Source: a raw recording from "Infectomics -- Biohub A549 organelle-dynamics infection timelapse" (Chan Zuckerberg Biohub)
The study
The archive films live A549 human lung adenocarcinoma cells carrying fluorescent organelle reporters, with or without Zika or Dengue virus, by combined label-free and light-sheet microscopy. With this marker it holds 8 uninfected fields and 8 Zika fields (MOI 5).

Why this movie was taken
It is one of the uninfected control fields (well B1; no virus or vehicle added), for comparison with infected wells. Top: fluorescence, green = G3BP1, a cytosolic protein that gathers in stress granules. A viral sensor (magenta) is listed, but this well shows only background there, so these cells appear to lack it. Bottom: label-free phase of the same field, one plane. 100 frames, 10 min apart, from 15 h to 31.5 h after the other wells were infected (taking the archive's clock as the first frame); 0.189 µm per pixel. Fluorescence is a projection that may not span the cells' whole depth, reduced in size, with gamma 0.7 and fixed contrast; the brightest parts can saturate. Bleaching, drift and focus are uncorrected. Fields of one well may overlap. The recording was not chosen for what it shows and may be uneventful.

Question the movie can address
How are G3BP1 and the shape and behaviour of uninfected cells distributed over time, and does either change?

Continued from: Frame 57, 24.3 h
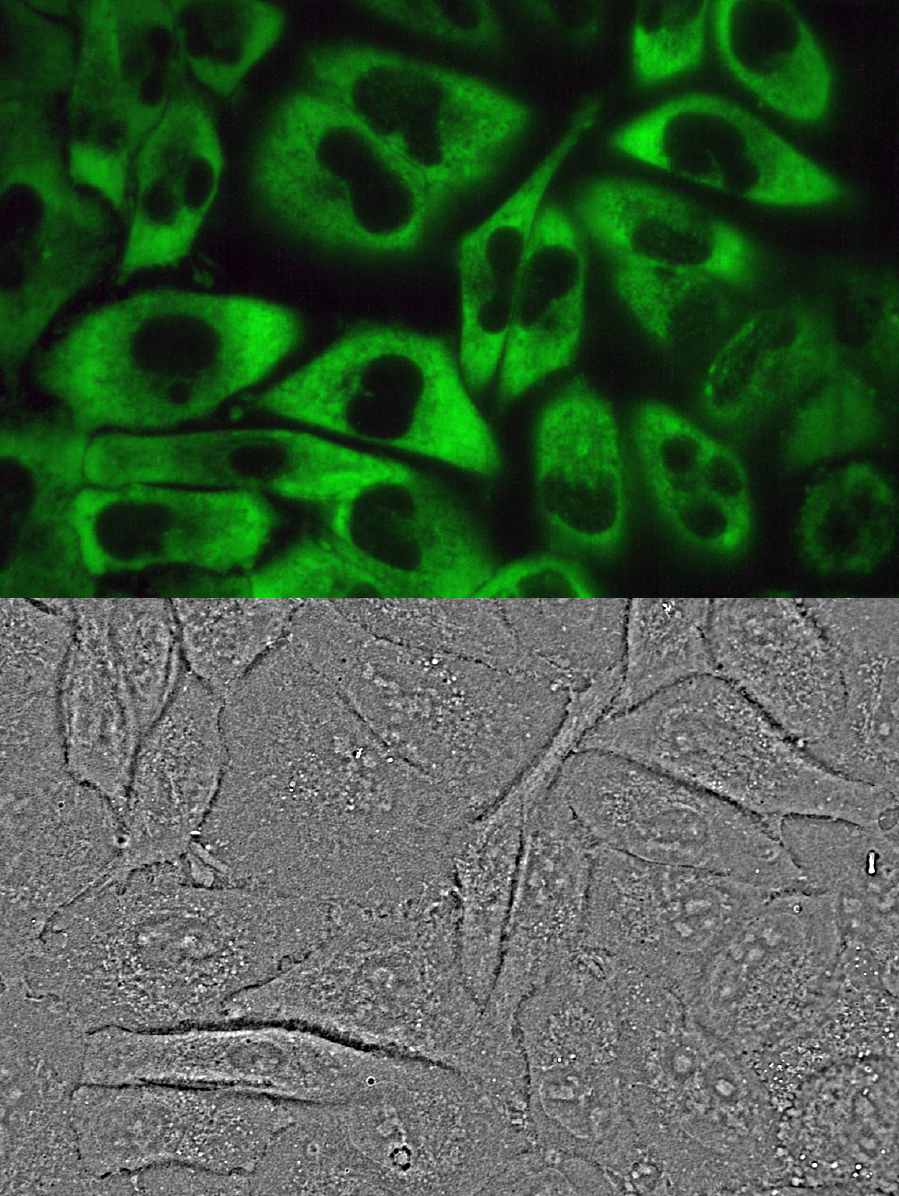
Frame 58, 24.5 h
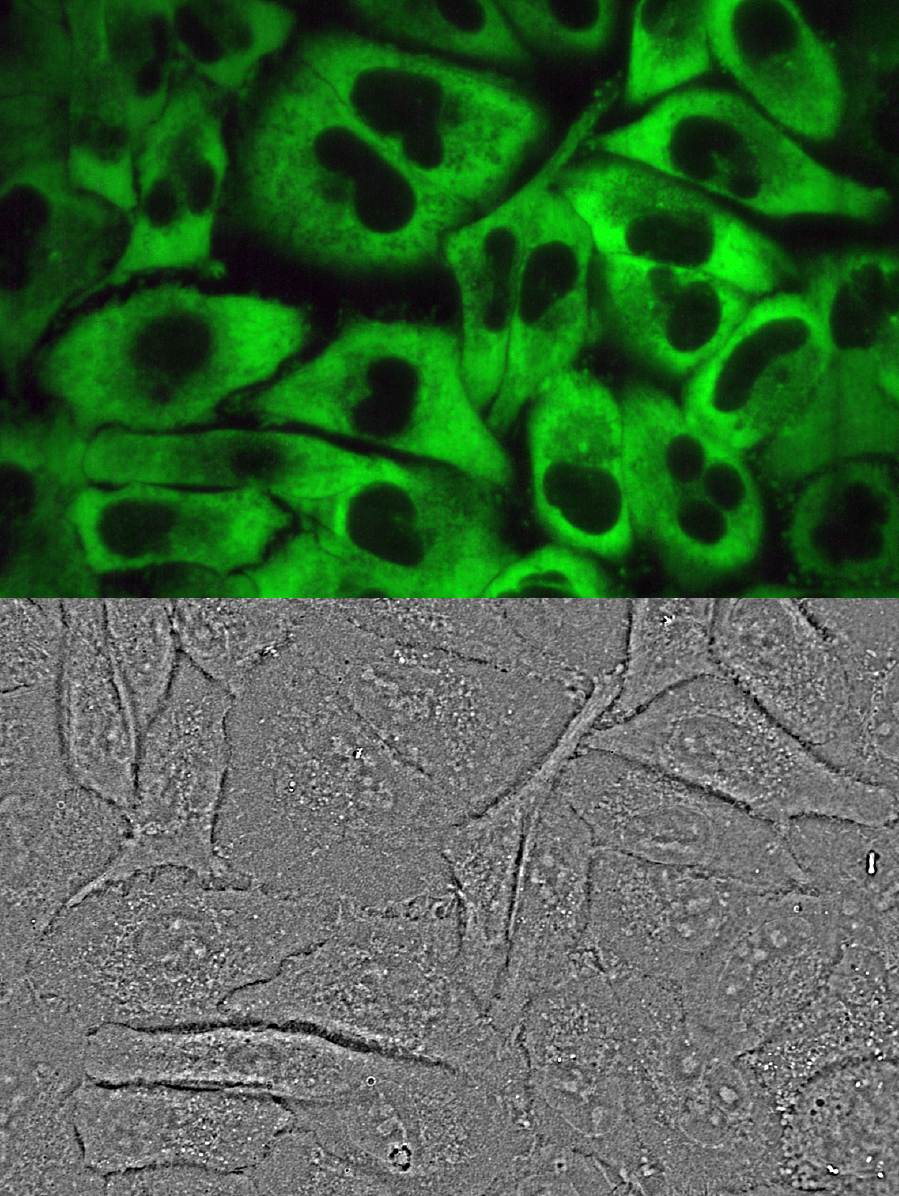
The sheet changes little in these ten minutes, and its cytoplasmic G3BP1 stays dispersed. The fluorescence plane has dropped back, so lamellae refill the gaps, which phase had shown were already covered. The streaks over the flatter right-hand nuclei vanish and those nuclei become smooth, sharply G3BP1-free ovals and beans, which supports superficial cytoplasm over granules.

The shift also exposes differences in cell height. As the flat cells' nuclei sharpen, those of several left-hand cells, including the long horizontal one, turn hazy, probably because these nuclei ride higher with cytoplasm beneath them.

In the bean-shaped right-hand nucleus, the concavity faces a G3BP1-poorer zone holding a few tiny puncta, matching the juxtanuclear pattern seen from the start; membranes of the Golgi region probably crowd out cytosol there. The three compartments remain separate and clean-edged. The corner cell still has a ragged margin with G3BP1-positive specks outside it, probably shed fragments or fine protrusions.

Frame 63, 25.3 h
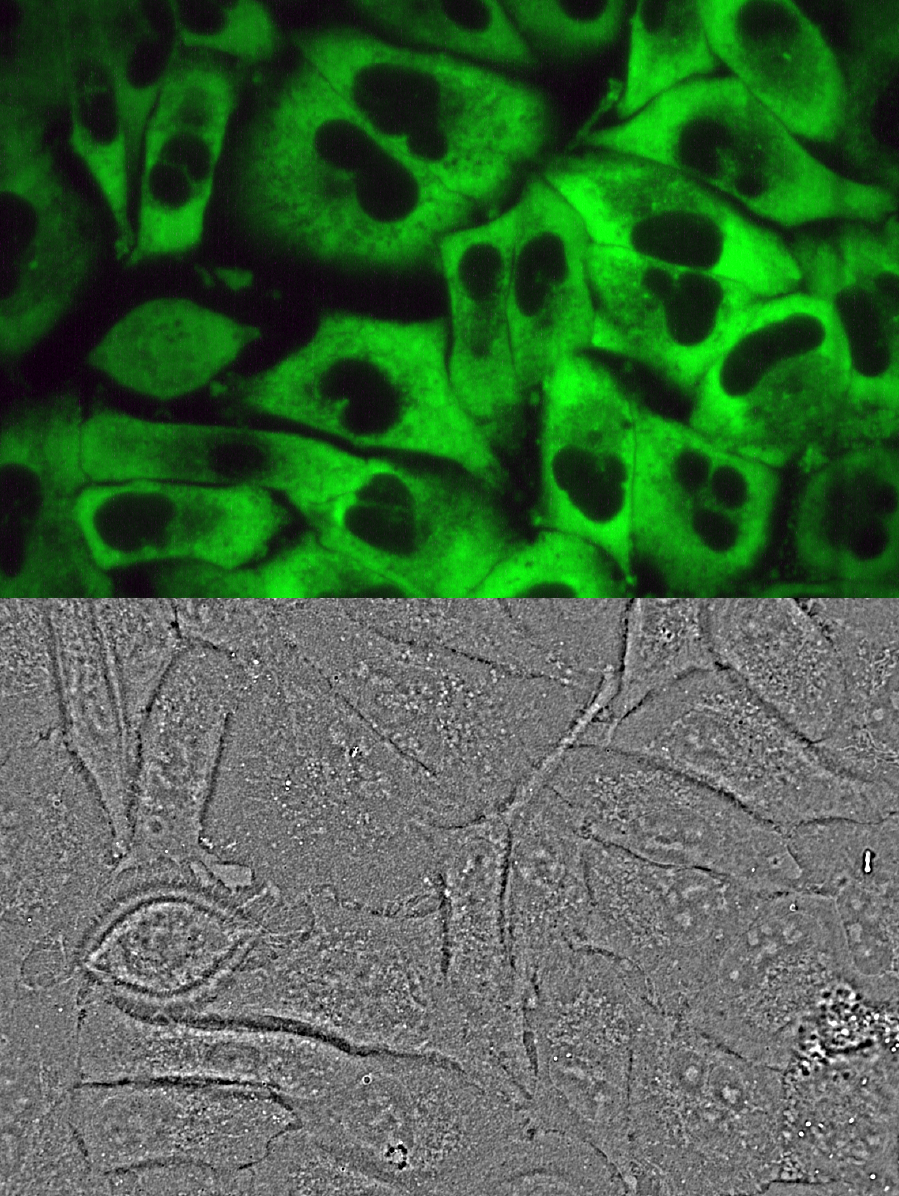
Another cell probably enters mitosis while one at the right edge probably dies. The left-hand cell below the gap keeps a clear nucleus until 25.0 h, but by 25.2 h G3BP1 has filled the area, fitting nuclear envelope breakdown. It contracts into a haloed lemon shape by 25.3 h, its pointed ends still tethered by fibres. Actomyosin tension and loosening adhesions probably drive this, leaving G3BP1-containing scraps behind. No plate is visible yet, and its few small G3BP1-poor spots are exclusions, the opposite of stress granules.

Its right-hand neighbour stays in interphase while its nucleus folds: a thin cytoplasmic strand crosses it at 24.8–25.2 h, then the nucleus becomes a notched C. The cell below holds a similar strand from 24.7 h, so nuclei infold here without a granule response.

At the right edge, a dim, granular cell collapses. Still spread at 24.5 h, it is strongly refractile in phase by 24.7 h, and by 24.8 h its G3BP1 has drawn back into a beaded body, opening a gap where it lay. By 25.0 h it is a compact cluster, then loosens again over its neighbours. Violent blebbing before death is likely, although nothing here reports death, and the G3BP1 beads are probably cytoplasm-filled blebs rather than stress granules.

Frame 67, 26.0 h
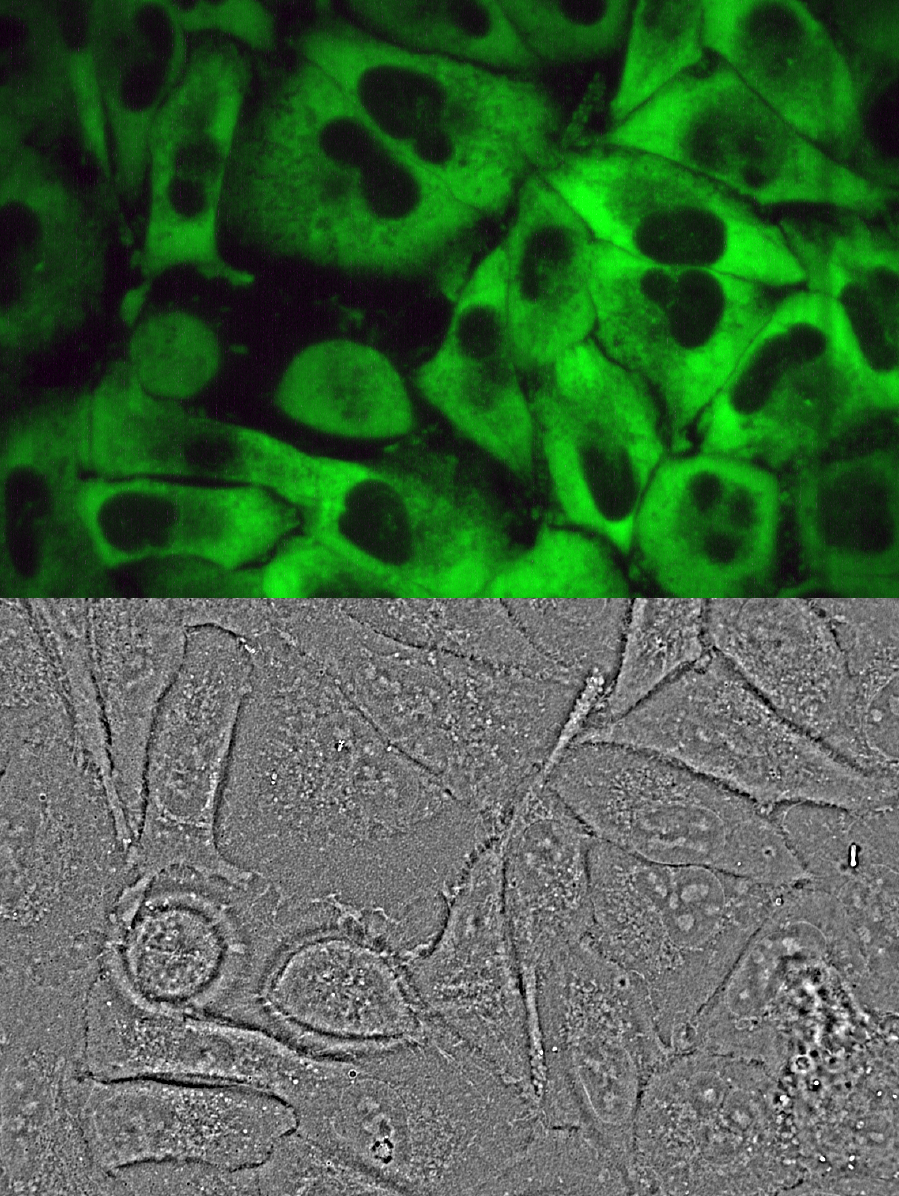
Mitosis spreads to a second cell beside the gap, again with no obvious granule response. The left-hand cell rounds into a sphere by 25.5 h and stays round and undivided through 26.0 h, about 50 minutes after its nucleus was lost, which is still compatible with mitosis. A faint line crossing it in phase might be a metaphase plate.

Its right-hand neighbour smooths its notched nucleus, withdraws its left side by 25.8 h and becomes a haloed dome by 26.0 h, with G3BP1 filling most of the nuclear area; envelope breakdown is likely. Its earlier fold may have preceded entry: in other cells, inward deformations of the nucleus increase in late G2 and early prophase (PMC10338514).

The three-compartment cell pulls in to a compact, thick-edged outline from 25.7 h. Its compartments shrink and blur at 26.0 h, but nearby nuclei blur too and nucleolus-like bodies persist in phase, so focus or increased height may explain this.

The central daughters slide past each other, the left one spreading toward the gap.

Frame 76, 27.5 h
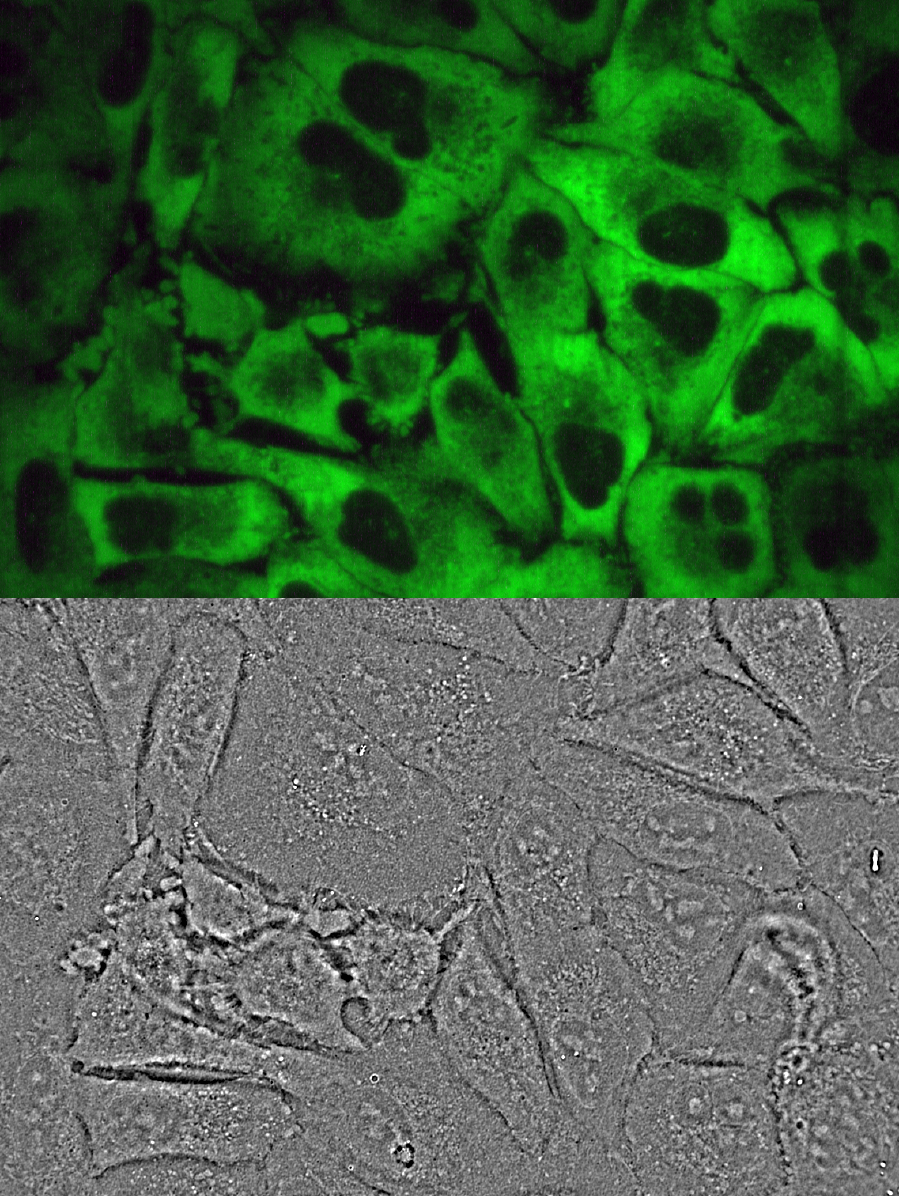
Both rounded cells beside the gap leave mitosis, but at very different speeds, and neither forms a granule response. The right-hand cell is a sphere by 26.2 h, elongates at 26.5 h and is two blebbing daughters by 26.7 h, about 40 minutes after its nuclear exclusion faded. Small G3BP1-poor nuclei appear by 26.8–27.0 h, then enlarge while the cells respread.

The left-hand cell stays round and undivided until 27.2 h, two hours after losing its nucleus. Chromosomes that were slow to align may have kept its spindle checkpoint active. At 27.3 h it is a blebbing cluster, and by 27.5 h at least one angular piece has spread, with a probable sister below. Respreading favours late division over death, although neither shows a clear nucleus and scraps remain around them.

The three compartments sharpen again, so their blurring was not mitotic entry. The long process above the central daughters retracts by 27.0 h, and a slit opens between the pair, suggesting that their contact has weakened.

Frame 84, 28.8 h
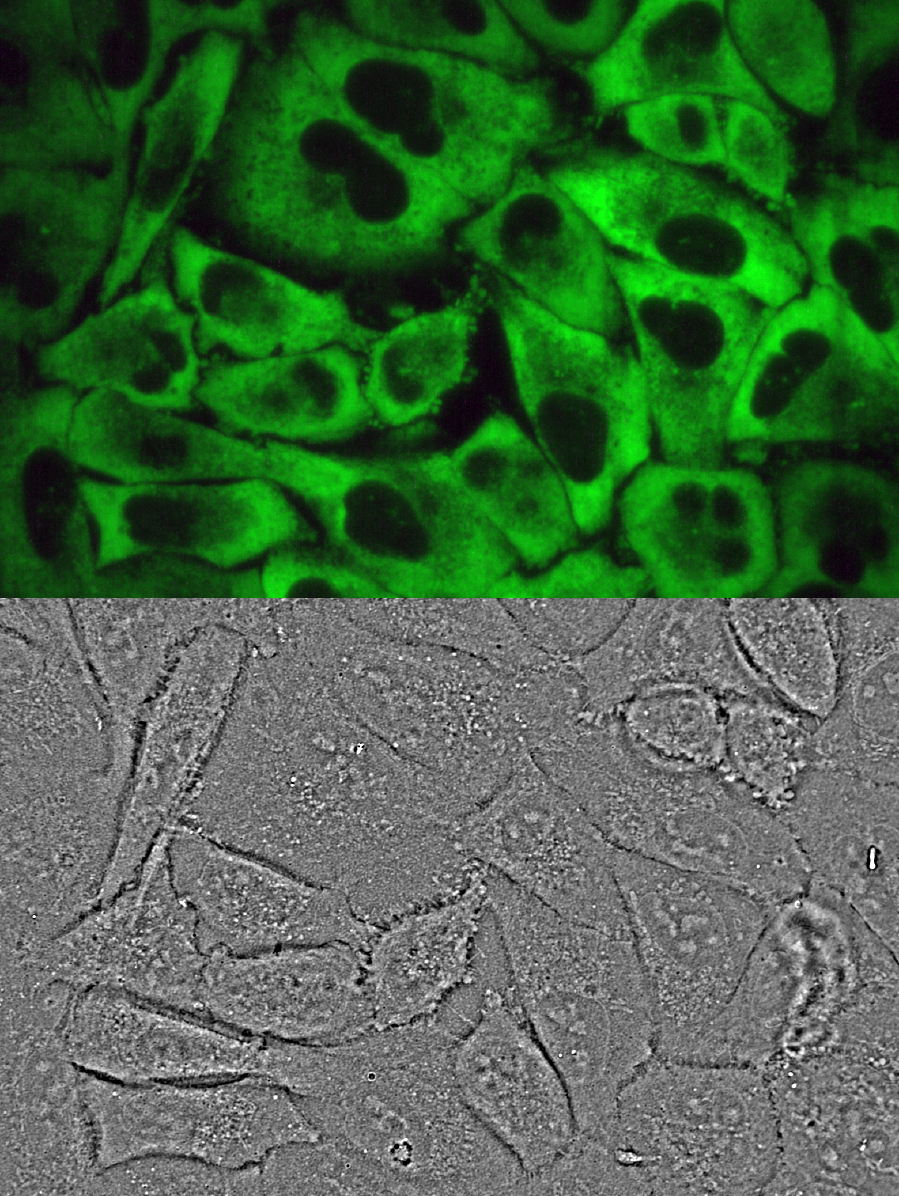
The upper-right cell completes a brisk division while the last pair beside the gap recovers from a slow one; cytoplasmic G3BP1 shows no granule response. The upper-right cell still shows a nuclear area at 27.7 h, but by 27.8 h it is a smooth, rounding oval without nuclear exclusion; it is a haloed sphere by 28.2 h, then two blebbing daughters by 28.3 h. By 28.8 h one has a small, clear nucleus and its sister's is still hazy. The neighbour above them is now a smooth, thick-edged oval whose nuclear area has filled with G3BP1, probably entering mitosis.

Both cells from the left-hand mitosis have spread and regained G3BP1-free nuclei, confirming late division over death. The lower nucleus is notched, possibly from uneven reassembly. The inner right-hand daughter keeps a beaded margin, probably blebs or retraction remnants.

Beside the gap, the left central daughter withdraws its upper point by 27.7 h, widening the slit, then partly regrows it. Its sister extends an upper point along the gap, suggesting renewed protrusion where contact was lost.

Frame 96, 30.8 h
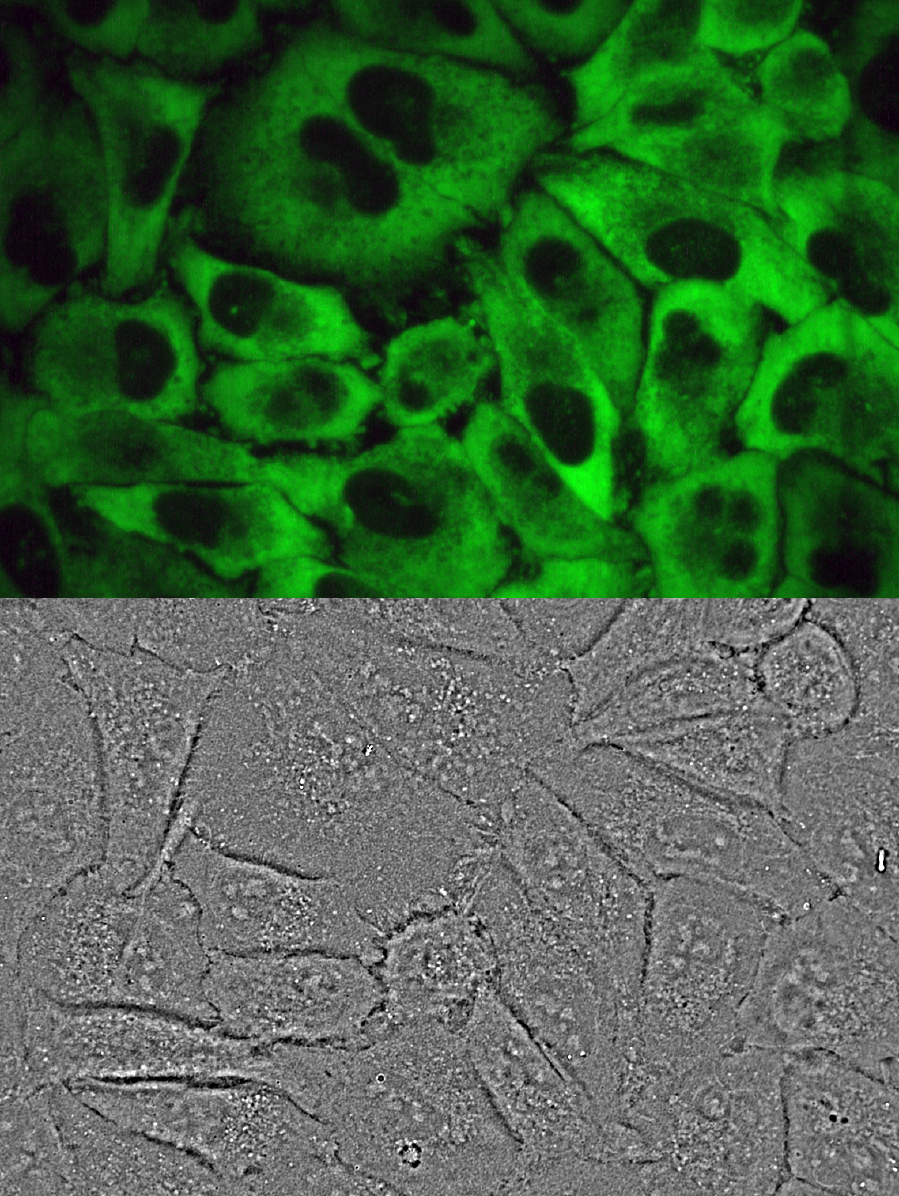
The sheet closes a gap and completes another division, with no stress-granule response. At the upper right, the smooth oval cell rounds by 29.2 h, elongates by 29.5 h and is two daughters by 29.7 h, the outer one blebbing around a G3BP1-poor chromatin bar, which confirms its mitotic entry. At 30.8 h one daughter is still rounded, while the pair from the 28.3 h division has flattened into long, overlapping shapes.

The central gap widens until about 29.5 h, then nearly closes by 30.8 h in both channels. The beaded right-hand daughter first spreads over its rim, and the small cell below extends a point up it; protrusion into free space probably drives this. The beaded cell then draws in with a ragged edge. Having divided four hours earlier, it is probably losing adhesion rather than re-entering mitosis.

The far-left cell's cleft nucleus becomes a smooth oval, so such folds can reverse. The three compartments and the bilobed right-hand nucleus haze late, perhaps through focus or cell height. The refractile cluster, probably remains of the cell that collapsed at the right edge, fades from phase after 30.0 h, detached, cleared or out of focus.

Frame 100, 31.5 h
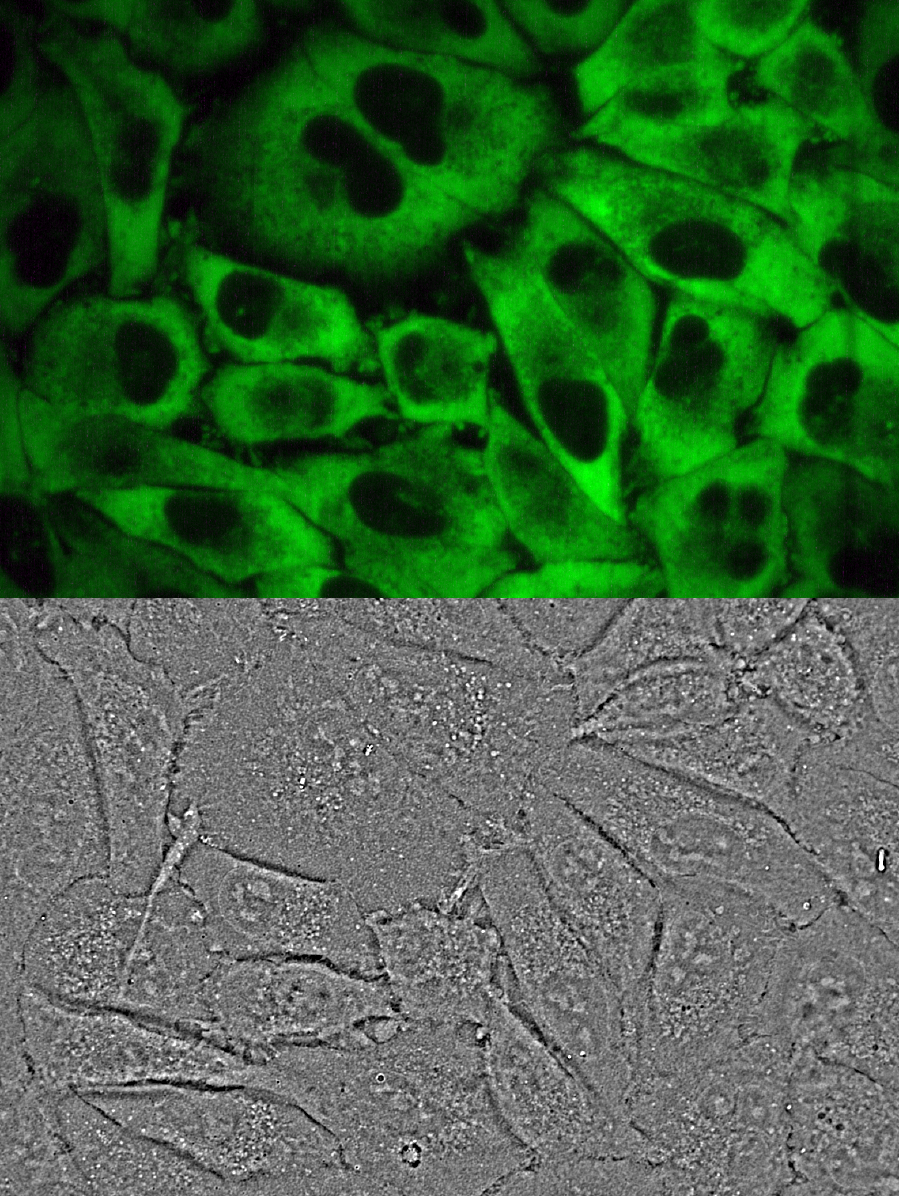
The sheet ends the recording still spreading and rearranging, with G3BP1 dispersed and no granule response. The rounded upper-right daughter loses its thick phase border by 31.3 h and becomes polygonal, so its re-adhesion was delayed, as in some earlier sisters.

The beaded cell at the former gap regains straight sides and corners by 31.5 h. It keeps a curved G3BP1-poor nucleus throughout, supporting transient loss of adhesion over mitotic entry. Beside it, the left central daughter re-forms a sharp upper point and straightens its facing edge, reopening a narrow slit, probably through tension between anchored ends. The upper-left triangular cell withdraws its right upper corner, leaving fibres in phase, while lengthening toward the opposite side.

The three compartments and bilobed nucleus sharpen again, favouring focus or cell height for their haze.

Across 16.5 h, this field shows twelve divisions, a few more probable ones at its edges, one probable death, frequent retraction and nuclear folding, but only a few juxtanuclear puncta: in this uninfected field, shape changes while G3BP1 stays dispersed.

